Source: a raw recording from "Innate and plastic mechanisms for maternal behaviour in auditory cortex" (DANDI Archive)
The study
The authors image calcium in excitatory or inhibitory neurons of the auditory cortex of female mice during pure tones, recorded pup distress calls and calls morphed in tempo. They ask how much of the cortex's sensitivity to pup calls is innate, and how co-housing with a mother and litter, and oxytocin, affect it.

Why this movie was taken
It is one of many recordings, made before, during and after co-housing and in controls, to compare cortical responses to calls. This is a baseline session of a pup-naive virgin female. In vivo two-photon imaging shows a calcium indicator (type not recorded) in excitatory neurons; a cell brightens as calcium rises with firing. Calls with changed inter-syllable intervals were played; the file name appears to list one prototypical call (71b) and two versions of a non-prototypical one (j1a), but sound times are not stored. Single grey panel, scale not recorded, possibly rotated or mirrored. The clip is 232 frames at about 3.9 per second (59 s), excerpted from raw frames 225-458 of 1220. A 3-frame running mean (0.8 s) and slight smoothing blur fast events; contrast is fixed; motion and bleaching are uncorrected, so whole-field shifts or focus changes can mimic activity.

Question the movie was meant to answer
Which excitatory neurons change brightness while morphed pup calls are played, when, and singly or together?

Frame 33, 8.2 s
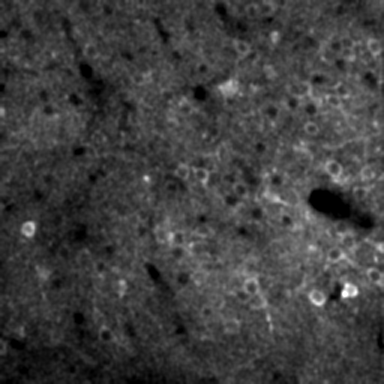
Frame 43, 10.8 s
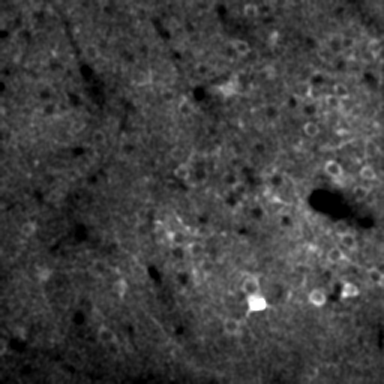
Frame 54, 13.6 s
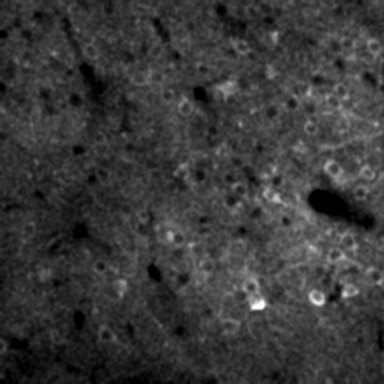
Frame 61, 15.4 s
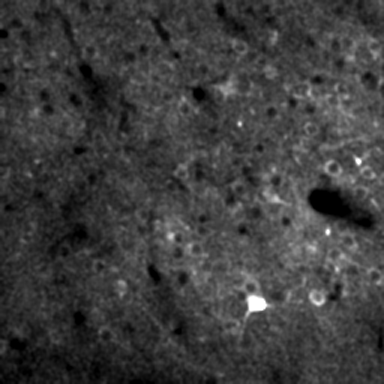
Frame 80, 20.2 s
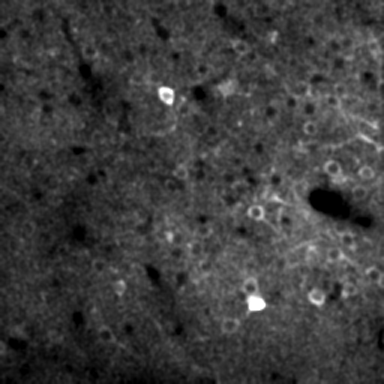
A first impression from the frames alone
The same two distant neurons repeatedly become active together while most of the field stays quiet. Seen: the compact cell and the distant ring brighten together near 4.6, 25.1, 36.9 and 55.8 s, and three of these events fall in a steady plane. Response size differs: the compact cell reaches the display limit only near 36.9 s, and that event overlaps depth motion. Inference: shared input, such as a repeated call, or membership of a spontaneous ensemble would explain the pairing better than chance. The uneven intervals (about 20, 12 and 19 s) do not identify a stimulus.

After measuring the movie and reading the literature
Two distant neurons usually light up together
In the auditory cortex of one mouse with no pup experience, two far-apart neurons brightened together in five of the six clear events seen in two one-minute clips, possibly because both answer the same played calls, although sound times are missing so the cause is untested.

The test that would show the cause, aligning activity with the sounds, cannot be run: sound times are not stored. What can be shown is that one pair of distant neurons in one mouse is active together more than chance allows.

A compact cell in mid-field and a ring-shaped cell near the left edge, about 180 pixels apart, have four clear events each in the main clip, and 4 of 4 are joint. In a second baseline recording of the same plane the compact cell has two strong events and the ring one; 1 of 2 is joint. Together 5 of 6 compact events are shared, and 5 of 5 ring events. The remaining compact event is plainly that cell alone, and weaker solo bumps occur in both cells, so the two are not locked. The main-clip correlation is 0.66, survives removing the largest event, the motion epoch or field brightness, and no circular shift matches it; in the second clip it is 0.61. The ring's image returns at each weak main event. Smoothing over three frames could blur timing but not create these matches. The excerpt, however, is 59 s of a longer file, and the pair was picked from thousands.

The intervals that looked uneven to the first reader are regular when measured from onset: 80, about 40 and about 80 raw frames, all starting 2 frames after a multiple of 40, or 10.24 s. Both file lengths fit such trials plus 20 frames. The second recording tests the idea: 2 of 2 strong compact events lie on the same grid. This makes a shared response to played calls the leading explanation, about 60%.

Several measurements go against it. The period was found after looking, and with any period from 20 to 70 allowed the chance is about 2%. The other 110 active spots in the main movie do not follow the grid, and the population result is mixed across six movies. Field brightness often folds at 20 or 40 frames, but randomised surrogates do so too often for this to count. Two weak compact bumps are off the grid. A spontaneous ensemble (about 25%) or movement (about 10%) therefore remains possible.

The source paper could not be opened. The nearest paper I opened, PMC6737089, already reports correlated, distributed pyramidal cells in mouse auditory cortex. What is left as new is a single pair, seen during pup-call playback in a naive virgin, that partly repeats. The stimulus log would settle it: do the 40-frame blocks beginning at raw 240, 320, 360 and 440 share a call that those at 280 and 400 lack?

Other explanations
1. Spontaneous ensemble, not sound-driven: about 25%. For: variable size, missed trials, different companions each time, no grid lock of the other cells. Against: onset spacing, and 2 of 2 strong events on the same grid in the second recording. Needed test: silence or the stimulus log; cannot be run.
2. Movement or arousal, perhaps set off by sound: about 10%. For: event 3 has a large shift; field brightness rises at events. Against: 3 of 4 main events have little shift; pairing survives removing field brightness (0.65). No behaviour record.
3. Chance pairing found by search: about 3%. For: best few of 5,901 pairs. Against: 4 of 4 joint, and r = 0.61 in a second recording.
4. Focus, motion, neuropil or processing artefact: about 2%. Against: soma-shaped images at fixed places, changing amplitude ratio, in-plane events.
5. A direct connection between the cells cannot be tested at 3.9 frames per second with a 3-frame mean.

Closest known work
Nearest opened: PMC6737089 (passages), mouse A1 two-photon of pyramidal cells in ongoing and tone-evoked activity, with heavy-tailed pairwise correlations read as shared input or interaction at a distance. Same: distributed co-active cells of variable membership. Differs: tones, many cells. Left as new: only that one such pair is seen in a naive virgin during pup-call playback, partly repeating in a second recording.
PMC12685297 (passages): co-tuned cells spatially intermingled, different subsets on each repeat. Differs: tones, optogenetics.
PMC2214813 (passages): sounds strongly drive less than 5% of cells at an instant in awake rat. Differs: single-cell electrophysiology.
PMC7459331 (abstract only): sparse ~5% of layer 2/3 cells respond to a trained sound. Differs: training.
PMC13321355 (passages): brain-wide responses to infant cries, citing this study. No cell-pair analysis seen.

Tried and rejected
Neuropil contamination: rejected by partial correlation and ring-image match. One event dominating: rejected in main, 0.65 without event 2. Motion: rejected for 3 of 4 events. Compact cell never alone: rejected. Grid lock of all cells: not supported, including main without the pair; detected cell events do not fold best at 40 in any of the five movies tested. Field-brightness period as proof of sound: withdrawn, since surrogates reach it.
Processing: the 3-frame mean spreads an event by one frame each side, and could not join events in separate places over many seconds; it does hide which cell leads. The excerpt was a chosen 59 s of a longer file, so the 4 of 4 rate may not hold for the rest. Fixed contrast clips the compact peak, so its amplitudes at events 2 and 3 are lower bounds. No projection was used.

